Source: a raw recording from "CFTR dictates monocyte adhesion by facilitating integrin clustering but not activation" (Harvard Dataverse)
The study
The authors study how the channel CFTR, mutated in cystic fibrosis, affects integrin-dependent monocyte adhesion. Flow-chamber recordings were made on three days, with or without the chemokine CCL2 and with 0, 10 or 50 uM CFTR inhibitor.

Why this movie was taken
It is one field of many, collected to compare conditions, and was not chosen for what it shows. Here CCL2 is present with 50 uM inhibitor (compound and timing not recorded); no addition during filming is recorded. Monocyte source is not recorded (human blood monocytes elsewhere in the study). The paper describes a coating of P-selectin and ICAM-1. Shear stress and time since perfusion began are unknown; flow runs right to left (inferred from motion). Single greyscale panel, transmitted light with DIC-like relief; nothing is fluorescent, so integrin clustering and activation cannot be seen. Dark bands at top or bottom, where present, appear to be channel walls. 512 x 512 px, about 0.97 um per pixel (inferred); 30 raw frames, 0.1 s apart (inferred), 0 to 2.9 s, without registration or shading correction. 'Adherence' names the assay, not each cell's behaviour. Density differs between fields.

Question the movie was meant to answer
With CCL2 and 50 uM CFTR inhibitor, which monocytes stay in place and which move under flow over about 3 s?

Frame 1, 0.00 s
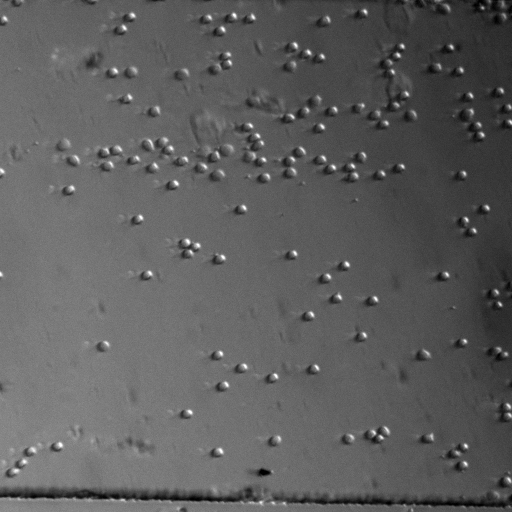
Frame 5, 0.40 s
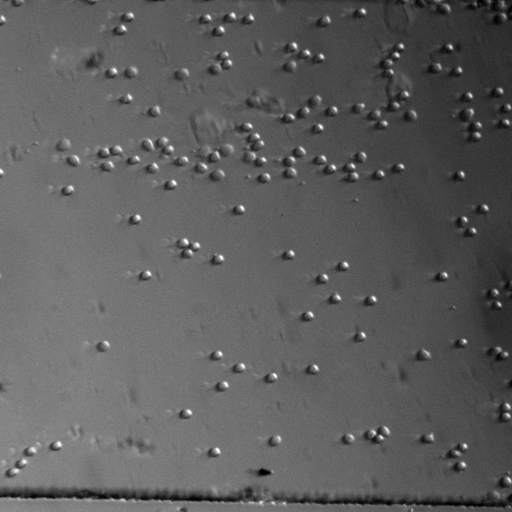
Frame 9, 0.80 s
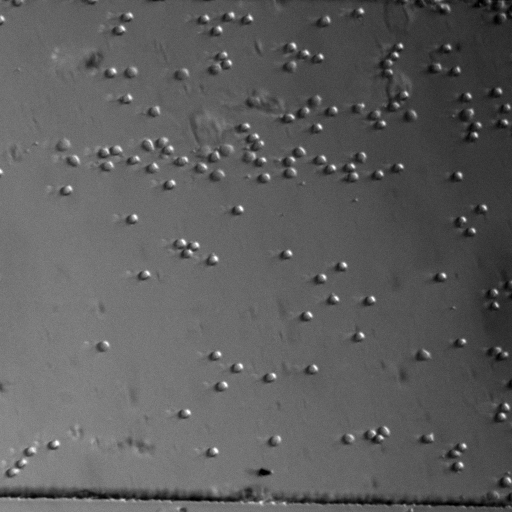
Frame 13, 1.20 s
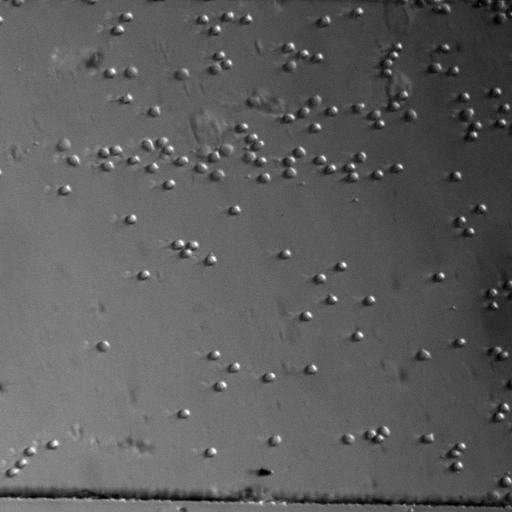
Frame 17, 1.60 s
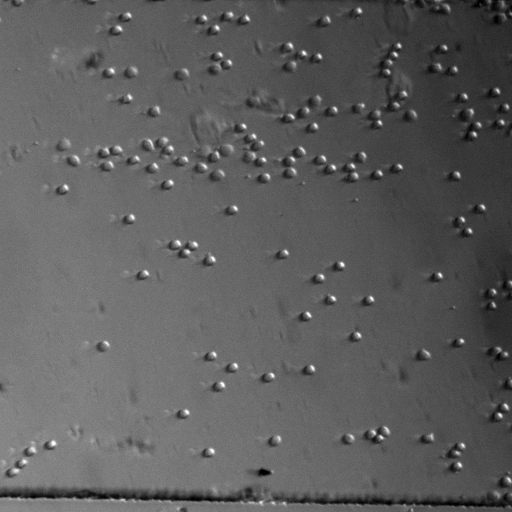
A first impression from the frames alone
Rolling and holding look like two stable states: no followed creeper passes to lasting arrest in 2.9 s. Frames: held cells move less than about 0.3 µm, creepers about 4-18 µm, with no followed cell in between and none switching to lasting arrest. If roughly 50 creepers were followed for 2.9 s (a rough count), zero switches gives an approximate upper limit of 0.02 arrests per second per cell, or a mean wait of about 50 s or more. Established: immobilised chemokine can trigger integrin arrest of rolling leukocytes within seconds or less. Inference: the creepers may be cells that do not respond to CCL2 (low CCR2, failed integrin clustering, or ground with little chemokine) rather than cells still on their way to arrest. This makes switching rate a more useful readout than the held fraction. One slowing cell near the loose group is a possible exception.

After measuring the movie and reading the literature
Held and rolling monocytes, no switch in 3 s
In this three-second clip, 66 tracked white blood cells stayed stuck and 61 kept rolling, and none was seen to change from one to the other, but three seconds is too short to show that these are two stable kinds of cell.

Stability cannot be tested here: the clip lasts 2.9 s, arrest rates with CCL2 alone are not measurable (8 movers), and no cell is labelled. What follows concerns one field, with four conditions compared by one or two fields each.

On a surface reported to carry P-selectin and ICAM-1, with CCL2 present, monocytes roll until integrins stop them. The first reader saw only stopped and rolling cells, with nothing between and no crossing, and proposed two stable states with non-responding rollers.

The observation is real. Of 66 held cells, 64 moved under 0.3 um; 61 rollers moved 3.7 to 17 um; none fell between 0.45 and 3.7 um. The one larger held displacement, backwards by 0.83 um, is a neighbour touching a held cell. None of 61 rollers stopped or paused for a second and no held cell was released. The test sees such events: 14 of 14 cells frozen artificially, and four stops without CCL2, one clear by eye. The suspected slowing cell kept moving at 0.9 um per second.

The wider claim is weaker. In another field of the same treatment the split remains but 12% of rollers move less than 3.6 um, against none here, and one of 163 stops briefly. Without CCL2 slow rollers fill the range continuously. With CCL2 alone one cell creeps from hold into motion. The wide empty gap is partly a matter of field.

The rate limit also shrinks. An arrest late in the clip cannot be recognised; simulated arrests show that the limit is a mean wait above 33-44 s, not 50 s or more. A 30 s wait, the scale quoted for neutrophils with IL-8, predicts three to four arrests and is disfavoured; one of one to two minutes is not excluded by this field. Both fields together lean slower. A roller's speed is scarcely remembered between halves of the movie (r=0.24, interval includes zero).

Best explanation: ordinary chemokine-dependent firm adhesion. Held cells are nearly absent without CCL2, over 90% with CCL2 alone or 10 uM inhibitor, and 24-52% with 50 uM. This agrees with the authors' stated adhesion defect. Held cells look flatter and cluster in space, consistent with earlier seating and uneven ground; both inferred. Whether rollers lack CCR2, fail to cluster integrins or sit on poor coating is untested.

The source paper could not be opened. Rolling and arrest as two outcomes are textbook. What remains is a count and a practical point: 3 s files cannot give roll-to-arrest rates; the study's 60 s recordings may.

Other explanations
1. Creepers are non-responding cells (low CCR2, failed clustering): about 10%, untested. For: no arrest in 352 effective cell-s over two fields under the strict rule. Against: one brief stop in field 3 under the 0.5 s rule; roller speed is poorly kept from half to half (r=0.24, 95% CI -0.03 to 0.48), so no fixed speed classes within rollers; most cells hold in the single CCL2-alone field (88 of 96).

2. Patchy ground, debris or local chemokine: about 15% as the main cause. For: neighbours share state above chance (0.67 vs 0.50, p=0.0005; field 3 0.79 vs 0.64, p=0.0005; CCL2 alone 0.89 vs 0.84, p=0.007). Against: no excess in CCL2+10 uM (0.92 vs 0.92) or without CCL2, where few cells are in the minority state. Clustering does not separate surface from secondary capture.

3. CCL2 selectively arrests slow rollers, emptying the gap: about 5% alone. For: movers are faster with CCL2+50 uM (medians 8.3 and 7.3 vs 5.7 and 4.8 um, p<1e-6). Against: truncating the no-CCL2 cells gives only 7.4 or 6.5, and the share of all cells above 8 um is higher (27-29% vs 10-20%), so flow, density or surface must differ too; field 3 keeps slow movers.

4. Tracking, drift or excerpting. The tracker does not make the gap. The 3 s excerpt does make 'no switching' likely for any slow rate, and one field's sampling contributes to the empty gap.

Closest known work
Nearest: PMC9692129 (passages opened): says the rolling-to-arrest transition of neutrophils on P-selectin/ICAM-1/IL-8 occurs within 30 s, citing earlier work, and reports tether stops of 0.4-0.8 s. Same adhesion ligands and question; differs in cell, chemokine and no inhibitor. What is left as new: only a count, 0 of 61 arrests in 2.9 s for monocytes with CCL2 and 50 uM inhibitor, with a wait limit of 33-44 s. It cites DiVietro 2001, not opened.

PMC3983478 (passages opened): arrest chemokines stop rolling cells 'in their tracks'; some only slow down. Same two outcomes; no rates in the passages read.

PMC3656870 (passages opened): immobilised MCP-1 (CCL2) changes THP-1 adhesion within 100 ms by AFM; different integrin pair, no flow tracking.

PMC3392659 (passages opened): review of neutrophil arrest signalling.

PMC13685610 (passages opened): same group; actin cortex and integrin clustering; no switching rate in the passages read.

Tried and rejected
Drift and lost tracks as the cause of the gap. A blind detector as the cause of zero switches (14 of 14 frozen cells found). My first limit of 59 s: too strong, replaced by 33-44 s after simulating late arrests.

Outlier at -0.83 um in the main movie: a held cell touched by a rolling neighbour.

Field 3 cells at (y,x) 188,474 and 483,341: in the first the tracker shifted as a neighbour rolled away from a held cell; the second is ambiguous, possibly a slow release. Neither counted.

Against sharp separation: with CCL2 alone one held-looking cell creeps about 0.3 um and then reaches 1.75 um, flagged as a release.

Crowding as the cause of slower no-CCL2 rolling: the difference remains at low local density.

Short stops also occur without CCL2 (2 of 313 and 2 of 336 under the strict rule; 8 and 7 under the 0.5 s rule), so a stop seen in 3 s need not be chemokine arrest.

